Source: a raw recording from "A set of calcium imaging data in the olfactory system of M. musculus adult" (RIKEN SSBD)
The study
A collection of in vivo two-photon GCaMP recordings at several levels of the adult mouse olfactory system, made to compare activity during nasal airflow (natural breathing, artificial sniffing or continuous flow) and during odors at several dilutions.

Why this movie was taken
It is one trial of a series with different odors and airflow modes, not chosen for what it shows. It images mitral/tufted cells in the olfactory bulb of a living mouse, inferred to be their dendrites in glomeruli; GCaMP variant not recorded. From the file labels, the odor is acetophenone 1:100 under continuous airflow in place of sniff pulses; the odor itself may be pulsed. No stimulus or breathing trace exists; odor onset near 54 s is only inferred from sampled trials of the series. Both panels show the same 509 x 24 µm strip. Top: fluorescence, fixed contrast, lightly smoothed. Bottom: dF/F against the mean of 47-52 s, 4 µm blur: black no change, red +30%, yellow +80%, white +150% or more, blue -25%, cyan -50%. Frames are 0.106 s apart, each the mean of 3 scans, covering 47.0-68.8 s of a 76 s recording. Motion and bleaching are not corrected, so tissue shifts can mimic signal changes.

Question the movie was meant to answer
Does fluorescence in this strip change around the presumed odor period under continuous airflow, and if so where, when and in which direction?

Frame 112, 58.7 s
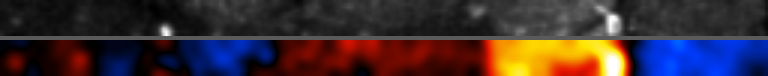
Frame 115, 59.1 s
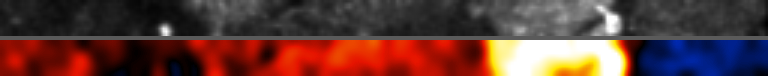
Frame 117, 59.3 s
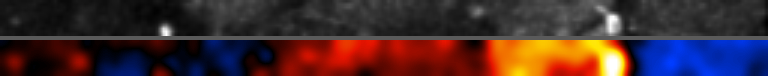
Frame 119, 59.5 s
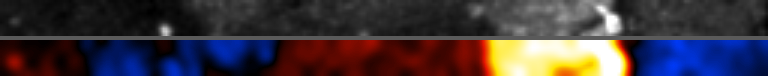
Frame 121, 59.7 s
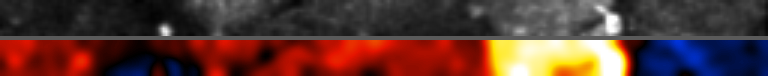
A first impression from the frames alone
Excited glomerulus falls below rest during late odor and stays about 20% low within its own borders. Frames: this tuft is among the first to be excited at 54.5 s and passes 100%. It sinks below rest between surges from about 58.7 s, and from about 61.3 s to the end it holds near -20% with fixed borders about 60 µm apart. The more strongly excited glomerulus returns close to rest. Knowledge: afterhyperpolarization and GCaMP decay are normally much shorter than 8 s, and presynaptic GABA-B inhibition and sensory adaptation can last seconds. Inference: tonic drive to this glomerulus is lost, through depressed axon release, lasting inhibition or receptor adaptation. The notes report that the loss recurs in a second acetophenone trial but not with guaiacol. A small depth shift is the main rival.

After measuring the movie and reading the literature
Odor-excited glomerulus goes dark after strong acetophenone
In a mouse's smell centre, one cluster of nerve endings that was among the first to light up to a strong odor faded while surges were still arriving, then stayed dimmer than at rest for at least 7 seconds, in 2 of 2 trials with acetophenone and 0 of 4 with a second, weaker-dosed odor; why is untested.

First, what could not be tested: sensory input, focal depth, dose (acetophenone 1:100 against guaiacol 1:1000) and a blank trial. The cause is therefore inferred. The sample is one glomerulus in one field: 2 of 2 acetophenone trials, 0 of 4 guaiacol trials.

Seen: this glomerulus is among the first to respond, rising 112% at 54.7 s. Its surges shrink over about 6 s, and from 58.85 s the troughs between them lie below rest, though the mean over 58.5-60.5 s is about zero. When surges stop it falls within about a second and stays near -19% to the end, at least 7 s, with almost no recovery. The suppressed region has the borders of the excited one, about 50 µm rather than the 60 reported. The true loss is larger, because detector offset was not subtracted: 61-64% with the display floor removed, but that floor is unknown.

The second acetophenone trial gives a nearly overlapping trace. In guaiacol trials the patch is excited by 44-63% and returns to rest. Resting brightness is normal at the start of both acetophenone trials, which argues against bleaching.

Against my reading: shared fluctuations in the patch shrink, but no more than dimming alone predicts, so I withdraw them as evidence of lost activity. Acetophenone trials also move more than guaiacol ones, the late patch texture matches less well, and one small spot doubles in contrast in Acp_10. For it: that spot hardly changes in Acp_9 despite equal loss; texture elsewhere is preserved; the two trials move at different times while the patch behaves alike; ±3 px simulated shifts give at most 8%; and late surges fill the same footprint. Depth remains unmeasured.

Inferred: more strongly excited glomeruli recover, against a general afterhyperpolarization or pH effect. Neighbours inhibited during odor recover above rest while this patch does not, against a shared inhibitory surround. Adaptation or block of this glomerulus's receptor neurons, perhaps with presynaptic inhibition, fits best.

Averaging three scans and blurring by 4 µm cannot make this; the strip and excerpt limit its extent and duration.

The nearest opened paper, on glutamate at mitral/tufted dendrites, reports adapting and biphasic glomeruli and suppression with reduced drive; another shows minutes of habituation from reduced peripheral input. What is left is a strong early responder held below rest for seconds. The likely source paper could not be read, and its Figure 8 may plot these traces. Axonal calcium or glutamate, a red reference, blanks and matched dilutions would decide.

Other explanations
1. Local or postsynaptic inhibition lasting seconds. For: the hazy and right-hand glomeruli are suppressed during odor. Against: they recover above rest (+10-14%) while this patch stays down, so a common surround does not explain it; a glomerulus-private one could. About 0.2.
2. Intrinsic mitral/tufted afterhyperpolarization. Against: more strongly excited glomeruli return to rest or above. About 0.06.
3. Depth shift or drift. For: acetophenone trials show larger steps (x -1.1, -1.6 px) than guaiacol (mean x displacement 0.25 px or less); patch texture matches baseline less well late (best r 0.82, 0.77) than in guaiacol (0.95-0.98), although dimming would also lower it; small spots change contrast, the one at column 265 doubling in Acp_10 (80 to 164). Against: that spot hardly changes in Acp_9 (136 to 143) though the patch loss is equal; other spots change in guaiacol trials too, without loss; texture elsewhere in acetophenone trials is as well kept (0.87-0.98) as in guaiacol (0.74-0.99); the step comes at about 58 s in Acp_10 and 55 s in Acp_9 while patch traces overlay; ±3 px shifts change the patch by at most 8%. Depth cannot be measured. About 0.06.
4. Bleaching. Acp_10 starts at the Acp_9 level and neighbours do not dim. About 0.01.
5. Acidification dimming GCaMP, or haemodynamics. Against: more active neighbours spared, sharp borders. About 0.03.

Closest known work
Nearest opened: PMC8059884 (passages). Glutamate imaging on mitral/tufted dendrites shows adaptation, stronger at high concentration; biphasic excited-and-suppressed responses in 3.5% of glomerulus-odor pairs; mitral/tufted suppression often with glutamate below baseline; receptor-neuron adaptation named as one cause. Same: excitation plus suppression in one glomerulus, tied to lost drive. Differs, and what is left as new: its suppression window ends 0.5 s after odor; no passage read describes an early, strong responder held below rest for 7 s or more within its own borders.
PMC4585128 (passages): 30 s odor cuts later glomerular responses to 70% at 1 min, recovering by 6 min, through reduced peripheral input. Differs: measures evoked responses, not resting fluorescence.
PMC3578271 (passages): inhibited glomeruli, and inhibited neurons that were continuously firing; those neurons resume rapidly after odor.
PMC11908152 (passages): suppression growing with concentration; excitation then lasting post-odor loss not found in passages read.
PMC6175855 (passages): calcium imaging sees inhibition only with raised resting calcium.
PMC3610170 and PMC8127944 (passages): nothing matching in passages read.

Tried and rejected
Withdrawn on rechecking: that loss of shared fluctuations shows loss of ongoing activity. Dimming alone predicts it in 2 of 2 trials.
Drift: bright-spot tracking, local cross-correlation, simulated ±3 px shifts, frame-wise position correlation, landmark contrast and texture matching do not explain the loss, but acetophenone trials do move more. A check stopped on a code error; only its first line is valid.
Bleaching: normal starting level in Acp_10.
Averaging and excerpting: the 3-scan average (0.106 s) and 4 µm blur cannot make a plateau of 7 s or a 50 µm patch, and both panels agree in direction. The narrow strip hides the rest of the glomerulus, and the excerpt ends at 68.8 of 76 s, so duration is a lower bound. The 47-52 s baseline is stable before odor.
Spectral comparison under continuous flow was too noisy to use; the same method finds 1.66 Hz in periodic trials. The bright spot is saturated, so not used as a focus check.

